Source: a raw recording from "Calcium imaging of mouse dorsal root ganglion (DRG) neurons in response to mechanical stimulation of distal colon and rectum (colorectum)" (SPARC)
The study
The authors remove the mouse colorectum with its spinal nerves and dorsal root ganglia (DRG) still attached, keep them in warm Krebs solution, apply mechanical and then chemical stimuli to the colorectum, and image the ganglia to find which neurons respond and where they lie.

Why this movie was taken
It is one of many recordings, covering ganglia T12 to S1 in many mice, made to catalogue responses; it was not chosen for what it shows. This is the L1 ganglion of mouse 20191203 (male, 9.4 weeks, saline group). VGLUT2 sensory neurons express GCaMP6f (brighter when calcium rises). Only a small share of them serve the colon. The stimulus, read from the file name, is probably graded distension (steps from 15 to 60 mmHg); onset times are not recorded. Top: widefield fluorescence, reduced in size. Bottom: the same field, aligned, showing each spot's rise over its baseline relative to its surroundings (black none, white 5%), lightly smoothed; it hides whole-field changes, and movement, focus shifts, debris or dust can light it up. 175 frames, 0 to 34.8 s, one kept in 20, so brief events can be missed. Scale not recorded.

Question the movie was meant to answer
Do any neurons in this ganglion change their calcium signal during the recording, and if so which, when and for how long?

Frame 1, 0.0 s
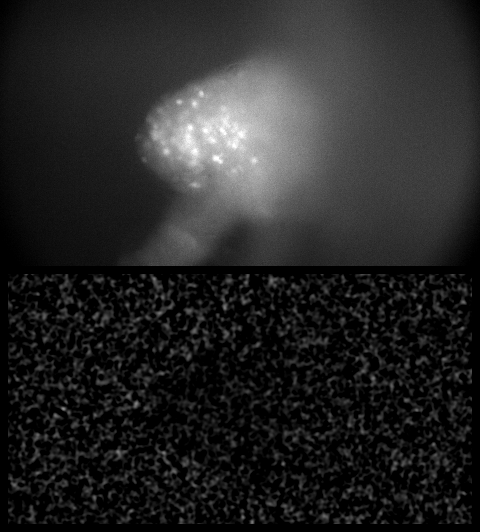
The L1 dorsal root ganglion houses the cell bodies of sensory neurons, each sending one axon branch out to the body and another to the spinal cord. Colonic afferents at this level, known from other work to run mainly in the lumbar splanchnic nerves, have stretch-sensitive endings in the gut wall. Distension opens mechanically gated channels there, and if the ending reaches threshold, spikes travel to the ganglion. Spikes that invade the cell body open voltage-gated calcium channels, and GCaMP6f brightens within a fraction of a second, then dims over roughly a second or more as calcium is cleared. The distension, probably graded, asks which few neurons here serve the colon and at what pressure they join in.

For now the ganglion appears to be at rest. Dozens of VGLUT2 somata stand out, crowded toward one end, while the rest of the ganglion is a diffuse glow, probably from deeper or out-of-focus cells and axons, and a nerve or root leaves it as a pale trunk. Steady brightness reflects reporter level, resting calcium and depth, so the brightest somata are not necessarily firing. No soma-shaped rise stands out in the change map, whose fine mottle also covers the empty bath and is weakest over the bright ganglion, as expected of camera noise.

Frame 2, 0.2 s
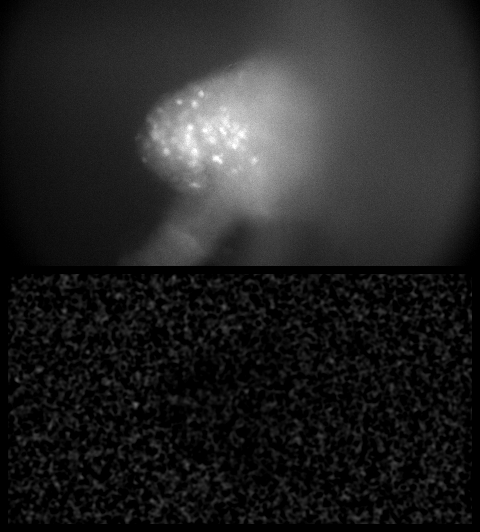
The ganglion still appears to be at rest: over this fifth of a second, no VGLUT2 soma among the crowded bright group brightens convincingly, and all keep the same relative brightness. Either the colonic endings have not been driven to threshold or, if spikes are arriving, they are too few to raise somatic calcium visibly. A short gap like this cannot separate the two. The mottle in the change map is weaker everywhere, including over the bath, so its fading is not a ganglion-wide fall in calcium.

One small spot at the blunt outer margin of the ganglion, near a faint soma-like point, is slightly raised at both times, whereas the surrounding speckle reshuffles. Persistence makes pure camera noise less likely. It could be a neuron with calcium already somewhat elevated, but a slight shift of the tissue edge would look the same. It is only a candidate, with no onset seen.

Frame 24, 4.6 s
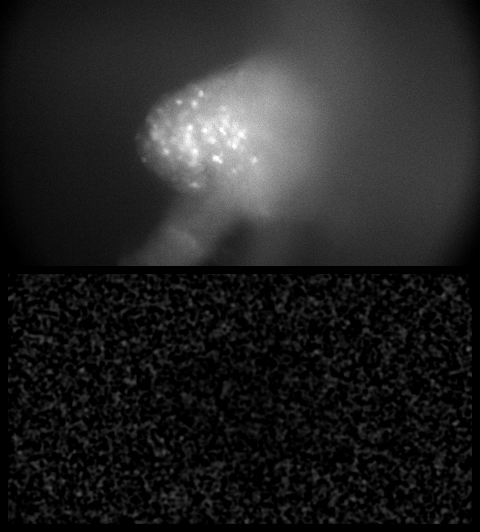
One neuron may be holding slightly raised calcium: a dim soma within the bright VGLUT2 group, in the half away from the blunt end, climbs within the first second to a little over 1% above its baseline, relative to its surroundings, and stays there to 4.6 s. Its neighbours stay flat, and it does not follow the ganglion's slight slide at 1.6 s, as a moving soma should. Maintained low-rate firing would suit this, since GCaMP6f needs 1 to 2 s to recover in DRG somata and closely spaced transients sum (PMC6513768). Yet the rise barely exceeds the flicker, and no onset of distension is recorded, so it is only a candidate.

The rest of the ganglion is quiet. The spot at the blunt margin persists faintly, dimmed on its inner side, as a slowly drifting tissue edge would be. A faint crescent beside the flank somata at 1.6 to 2.0 s appears as the ganglion slips by a few hundredths of a soma's width, so movement explains it better than a discharge.

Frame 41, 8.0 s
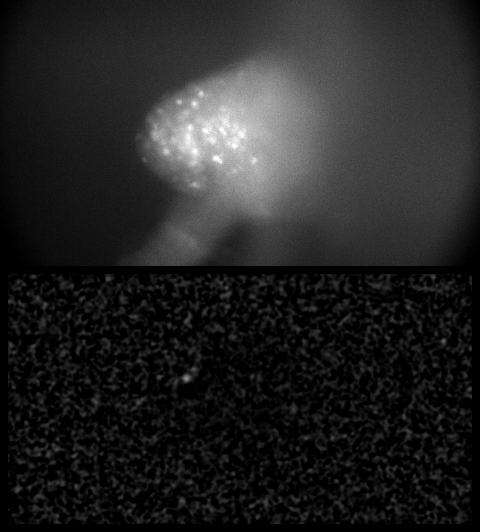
The dim soma within the bright group is giving up its slight calcium rise, while the flank produces a flash that looks more like movement than firing. The dim soma holds its rise of about 1% until just before 6 s, then drops to roughly half within about a second and is almost lost by 8.0 s. A plateau of about 5 s with a fading tail is what a few maintained spikes would leave. The published version of this preparation used 5 s pressure steps (PMC6513768), so one step could have driven it, but that is a guess without a stimulus time.

At 8.0 s a compact spot just inside the flank somata brightens by 7 to 8% between one frame and the next, together with weaker spots beside it. In the same frame several neighbours dim by 2 to 4%, including a bright VGLUT2 soma, and the ganglion has just slid slightly. Calcium entry would brighten cells without dimming their neighbours in step, so local flexing of the flank, or some other change in how its light reaches the camera, is the better reading.

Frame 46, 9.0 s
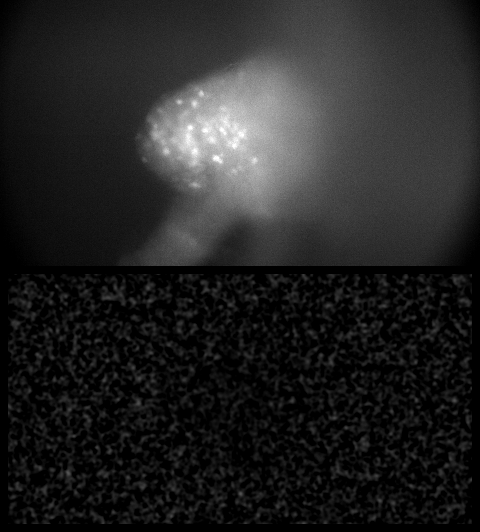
The flank flash is tissue movement, or another optical change, rather than a neuron filling with calcium. The spot is back at its resting brightness by 8.2 s, flashes again at 8.6 s by 5 to 6% and has gone by 8.8 s, with only a slight flicker at 9.0 s. GCaMP6f usually takes 1 to 2 s to recover in DRG somata in this preparation (PMC6513768), so a calcium rise that large should leave a clear tail. At 8.6 s the same neighbours dim by 1 to 4% as at 8.0 s, which also speaks for redistributed light.

The whole ganglion meanwhile slides by a few hundredths of a soma's width. Gut contraction, distension or bath flow could tug the attached nerve, but each is a guess. The faint spot at the blunt margin still suits slow drift of the tissue edge. The dim soma in the bright group has almost reached baseline, and no other VGLUT2 soma shows a convincing calcium rise.

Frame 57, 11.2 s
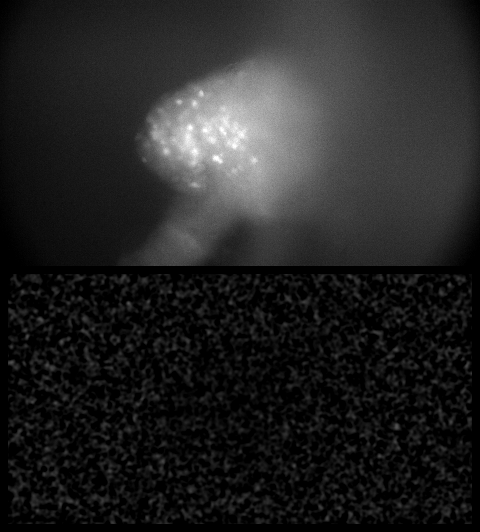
The ganglion's flank flashes again, and local movement explains it far better than neurons discharging. The flank is still at rest at 9.4 and 9.6 s. At 9.8 s three spots brighten together by 6 to 8%, while neighbouring somata, among them a bright one of the main group, dim by 2 to 5%. In that frame the ganglion also slips back towards its earlier position. The brightening is roughly halved at 10.0 s, absent at 10.2 s, back as an elongated patch at 10.4 s and gone at 10.6 s, with a last weak flicker at 11.0 s.

This on-and-off course is not the smooth decline that calcium clearance and GCaMP6f unbinding would give after a burst. Gains and losses in neighbouring cells at the same instant point to a patch of tissue tilting, or to something refractive in the bath above it. Outside this patch the bright VGLUT2 group keeps its brightness, and the ganglion is quiet again by 11.2 s.

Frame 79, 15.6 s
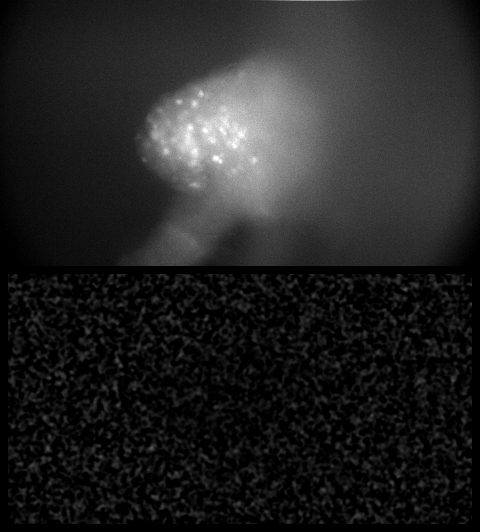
The ganglion is quiet again, and between 11.2 and 15.6 s no VGLUT2 soma shows a rise that stands out from the flicker. The bright group keeps its relative brightness, the flank does not flash again, and the dim soma that was slightly raised earlier stays at baseline.

This silence argues against strong sustained discharge in any visible neuron, but it says less about the pressure in the colon than it might elsewhere. At this level colonic afferents run in the splanchnic pathway, where muscular stretch afferents make up only about 10% of mechanosensitive fibres and adapt faster than pelvic ones, and about half are mesenteric afferents, often rapidly adapting and with high thresholds (PMC6288476). Even a held distension could therefore leave these somata mostly silent after the first spikes. The colon may equally be unstretched at this moment, or the responders too deep to register. The lack of flashes while the tissue lies still fits the view that movement made them.

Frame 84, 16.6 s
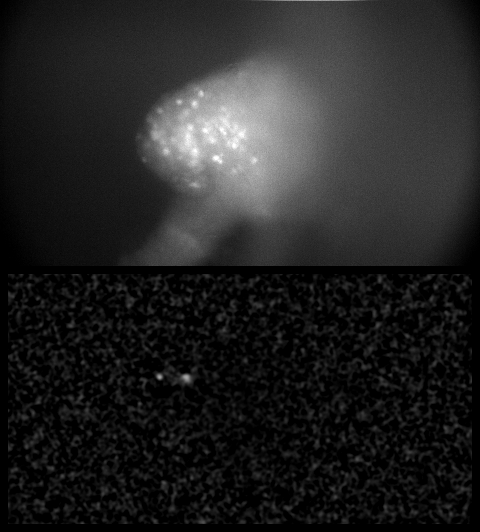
The flank flashes once more, and again the tissue rather than calcium seems to be responsible. It rests at 16.2 and 16.4 s. At 16.6 s two spots brighten abruptly by about 9%, one on a small visible soma toward the blunt end and the other just inside the flank row, where the earlier flashes appeared. A third spot beside the row brightens less.

Spikes invading two somata could raise calcium that fast, but they could not make other cells lose light. In the plain fluorescence of the same frame, neighbouring patches dim by 2 to 6%, including a bright VGLUT2 soma of the main group, so the dark surround is real and not made by comparing each spot with its neighbours. Brightening and dimming in step suit a patch that tilts or is briefly seen through something refractive. The same sites brighten and dim in another recording of this ganglion made during mucosal shear, so the pattern is not specific to this stimulus. The bright somata away from the flank stay unchanged.

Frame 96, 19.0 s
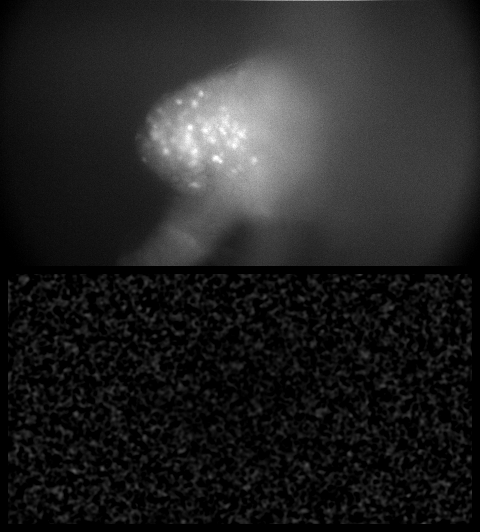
The flank repeats its flash several times and then falls still, behaving like an unstable patch of tissue rather than neurons firing in bursts. The pair seen at 16.6 s is gone by 16.8 s. Weaker flashes follow at 17.2, 18.2, 18.4 and 18.8 s, each in the same places, and all is at rest by 19.0 s. Separate flashes drop to baseline within 0.2 s, so no flash fades as calcium clearance and GCaMP6f unbinding would require.

Each flash is matched by dimming of the same neighbours by about 1 to 6%, and over the patch the light gained and lost nearly balances. Shared input to a few neurons, or coupling between them, could synchronise rises but not these losses. As the flashes die out, the ganglion slides back by a few hundredths of a soma's width. What moves it is not known. Gut contraction seems less likely if the bath held nifedipine, as in the published version of this preparation (PMC6513768). The bright somata beyond the patch stay unchanged.

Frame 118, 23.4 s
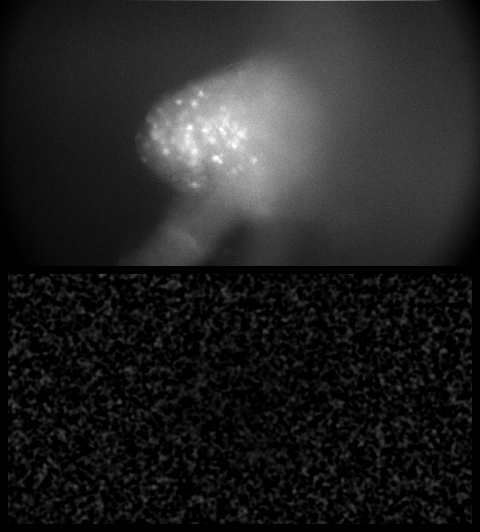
The ganglion has fallen quiet again: from 19.0 to 23.4 s no VGLUT2 soma rises clear of the flicker, and the flank patch that flashed between 16.6 and 18.8 s stays at rest. The bright somata keep their relative brightness, so no visible neuron appears to be holding strongly raised calcium. A very brief flash, or a few spikes, could still fall below notice.

The flank flashes so far form two loose clusters, around 8 to 11 s and 16.6 to 19 s, with several seconds of silence after each. The ganglion settles into nearly one position during this pause, as it did between about 2 and 7 s, whereas it slid a little during both clusters. That association fits intermittent tugging of the nerve, or a pulse of fluid, better than intermittent firing, although the driver is unrecorded. Two clusters are too few to establish a rhythm.

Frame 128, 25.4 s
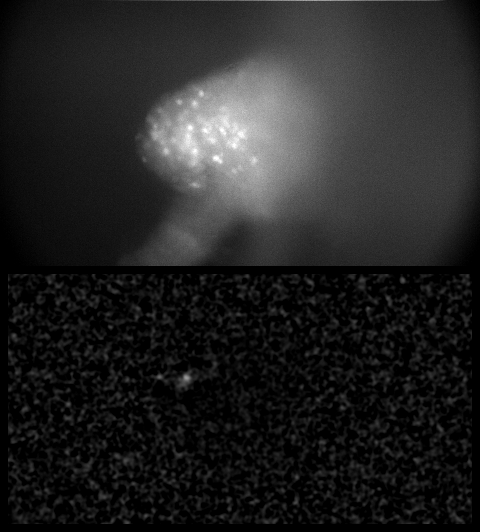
The flank patch is moving again, and its third episode makes the recurrence look periodic. The ganglion starts to slide at 24.8 s, when only a faint patch shows beside the flank row. The plain fluorescence flashes at 25.2 s, with the spot inside the row up by 5 to 6% and its companions up by 3 to 4%, while the usual neighbours dim by 2 to 5%. By 25.4 s the tissue is already close to its resting brightness. The broader rise still shown in the change map at that time is smoothed from neighbouring frames, so it is not a slow build-up of calcium.

Episodes beginning near 8.0, 16.6 and 25.2 s are spaced by about 8.6 s. Rhythmic gut contractions could excite the same afferents each time, but somata filling with calcium would not dim their neighbours, and here the slide begins before the flash. A regular tug on the nerve or a pulse in the bath remains the better guess. Bright somata away from the patch do not change.

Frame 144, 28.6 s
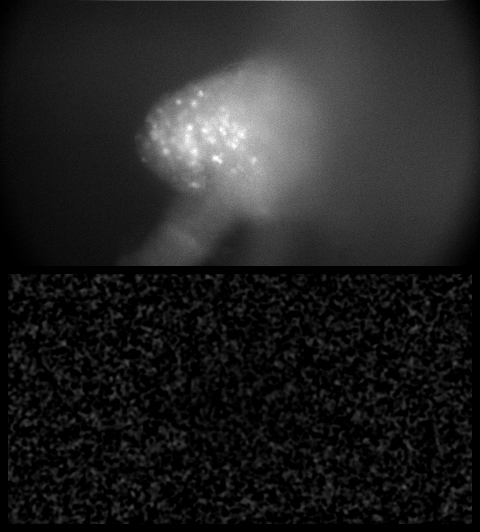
The flank flashes repeatedly while the whole ganglion lurches, which ties the signal to movement rather than to neuronal firing. Flashes peak at 25.6, 26.8 and 27.4 s, reaching 6 to 8% inside the flank row, with smaller ones at 25.8, 27.2 and 27.8 s. Between the main flashes the patch returns to rest, as at 26.0, 27.0 and 27.6 s. At 26.8 s the ganglion jumps sideways by about a twentieth of a soma's width and then stays there.

The spot toward the blunt end takes part in every strong flash, and in each the same neighbours dim by 2 to 7%, most of all a bright VGLUT2 soma at the edge of the main group. Cells that alternately gain and lose light within 0.2 s, in fixed places, behave like a patch that tilts in and out of view, not like somata clearing calcium over a second or two. A weak flicker remains at 28.4 s, and the flank is at rest by 28.6 s.

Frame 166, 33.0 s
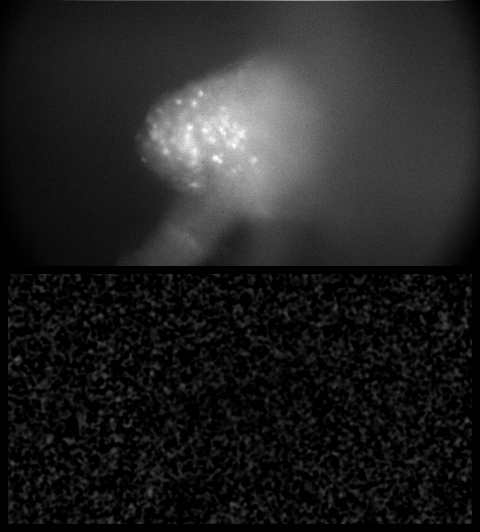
The ganglion is quiet once more: from 28.6 to 33.0 s no VGLUT2 soma rises above the flicker, and the flank stays at baseline. The strongest specks are no larger over the ganglion than over the empty bath, and none persists. The bright somata hold their relative brightness, so no visible neuron shows a strong lasting calcium rise, although sparse spikes in rapidly adapting splanchnic afferents could be missed.

The ganglion keeps the new position it took at 26.8 s throughout this pause, yet the flank does not light up. A simple sideways shift is therefore not enough to make the spots appear; the flashes need a change confined to the flank patch, such as a brief tilt or something refractive passing over it. With onsets near 8.0, 16.6 and 25.2 s, a fourth would be due at about 33.8 s, so this silence does not yet test the rhythm.

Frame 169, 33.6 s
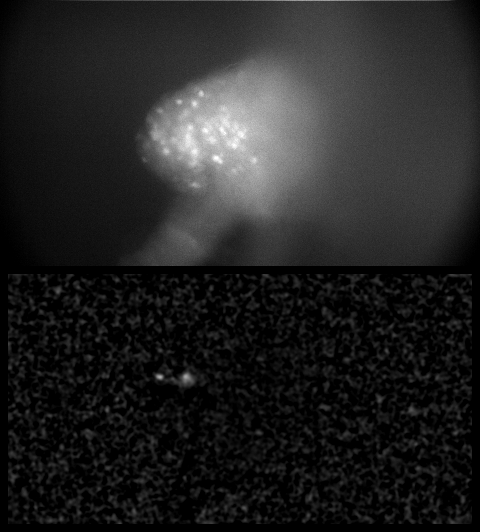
The flank patch flashes on schedule, as the ganglion slides back to its earlier position. The slide begins at 33.2 s and is complete by 33.6 s. The flank is still close to rest at 33.4 s; at 33.6 s the spot inside the row brightens by about 8% and the one toward the blunt end by almost 10%, in the places seen before. This meets the expected time, so recurrence every 8 to 9 s is well supported and chance flicker is unlikely.

The faint spots already visible in the change map at 33.2 and 33.4 s come largely from its smoothing over time, and the ring-like outline at 33.4 s is unlike a soma filling with calcium. The nearby bright VGLUT2 soma dims by 6 to 7% and other neighbours by 3 to 5%, so the main group does not stay wholly unchanged. A local tilt driven by whatever moved the ganglion accounts for gains and losses together. The driver could be the nerve being tugged or a pulse in the bath, but neither is recorded.

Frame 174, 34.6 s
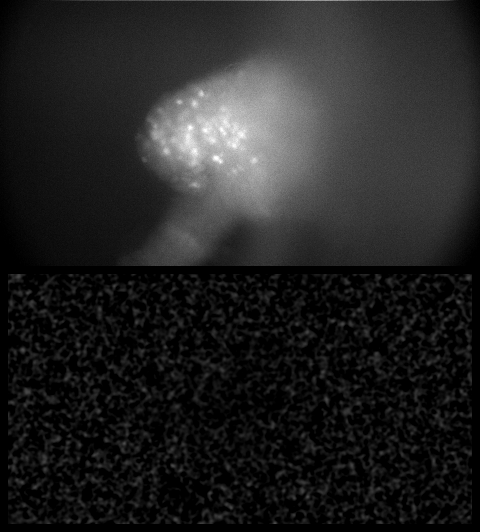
Both flank spots drop back to resting brightness within 0.2 s, which a calcium rise of 8 to 10% in DRG somata should not do. They are at baseline in the plain fluorescence at 33.8 and 34.0 s, then flash together again at 34.2 s by about 5 to 6% and are at rest at 34.4 and 34.6 s. The same neighbours dim by 4 to 5% at 34.2 s, including the bright VGLUT2 soma at the edge of the main group. GCaMP6f usually needs 1 to 2 s to recover here (PMC6513768), and warm tissue could not shorten that enough.

The fourth episode thus resembles the others: repeated, instantaneous exchanges of light among fixed neighbouring sites while the ganglion has just been moved. It reports the mechanics or optics of the preparation, not firing. No VGLUT2 soma shows a calcium rise in this interval.

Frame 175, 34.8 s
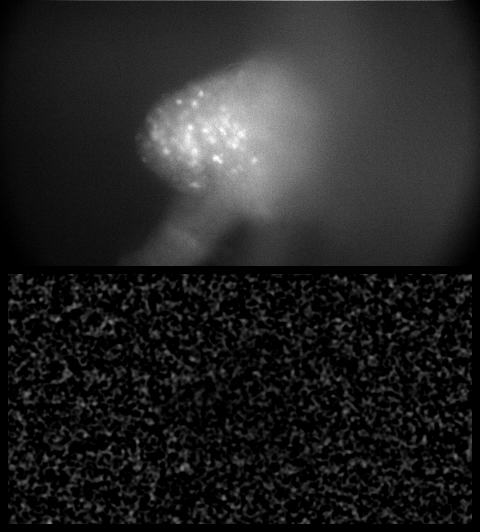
The ganglion ends the recording quiet: over the last fifth of a second no VGLUT2 soma rises convincingly, and the bright group keeps its relative brightness. The mottle strengthens everywhere, including over the bath, so it does not report a ganglion-wide calcium rise. A slight brightening inside the flank row is within the flicker, and no later frame can show whether another flash was starting. Earlier episodes kept flashing for 2 to 3 s, so the fourth, begun at 33.6 s, may be cut short.

Two kinds of change remain. The flank patch flashed in four episodes in which some cells brightened as their neighbours dimmed, which suits movement or optics rather than firing. One dim soma in the bright group was raised by about 1% for roughly the first 6 s, the only change with the slow fade expected of calcium, but too small to confirm.

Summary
The L1 ganglion holds VGLUT2 sensory somata whose peripheral endings can sense colonic stretch. Spikes that invade a soma open calcium channels and brighten GCaMP6f, which takes 1 to 2 s to recover in this kind of preparation (PMC6513768). Most somata kept their relative brightness from 0 to 34.8 s. A patch at the flank flashed in four episodes, at 8.0 to 11.0 s, 16.6 to 18.8 s, 25.2 to 28.4 s and from 33.6 s. In the strongest flashes two or three spots brightened by 5 to 10% in the plain fluorescence, usually dropping back within 0.2 s, while neighbouring cells, including a bright soma of the main group, dimmed by about 2 to 7% at the same instant. Light gained and lost nearly balanced, and the ganglion slid slightly in the same periods. This is the signature of a patch that tilts or is seen through something refractive, not of calcium. Separately, one dim soma in the bright group was raised by about 1% for the first 6 s and then faded, which could be a weak calcium response.

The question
The movie shows no confirmed responder. The flank flashes, clearest at 8.0, 9.8, 16.6, 25.6, 27.4 and 33.6 s, should not be counted as neurons: cells do not dim in step with a neighbour's calcium rise, and the same sites brighten and dim at other times in a recording of this ganglion made during mucosal shear. The one candidate is the dim soma, which rises within the first second, holds to nearly 6 s and is back at baseline by about 9 s. It is the most persistent rise in the ganglion, does not follow the tissue's shifts and does not recur, but it is small. Its duration matches a 5 s pressure step, as used in the published protocol (PMC6513768), though no stimulus time is recorded. A lone transient of 5% elsewhere in the ganglion should have been visible; one of 3%, about what a single spike gives (PMC6513768), could often be missed, as could flares between kept frames. Silence does not exclude distension, because splanchnic stretch afferents are few and adapt faster than pelvic ones (PMC6288476).

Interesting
1. The flank episodes recur every 8.4 to 8.6 s and coincide with small slides of the whole ganglion. I am confident of the recurrence and fairly confident it is not calcium, but not of the driver. A sideways shift alone is not enough, since the ganglion lay displaced from about 27 to 33 s and the patch stayed dark from 28.6 s. There are four episodes and probably four pressure steps, yet each episode that ends within the movie lasts 2 to 3 s rather than 5 s. If the bath held nifedipine, as in the published version (PMC6513768), gut contractions are unlikely. Recording colonic pressure and pausing the perfusion would separate the options, and a calcium-insensitive reference dye would show the same flashes if they are mechanical.

2. The dim soma could be a colonic afferent held near threshold during one step; low confidence. Repeating the distension with logged valve times and averaging full-rate traces would test it, and tetrodotoxin should abolish the rise if it comes from spikes.

3. The brightest somata show no calcium rise. They may serve other organs, or carry more reporter or resting calcium; low confidence. Colonic retrograde tracing would test the first, and a final high-potassium challenge would show whether they can respond.

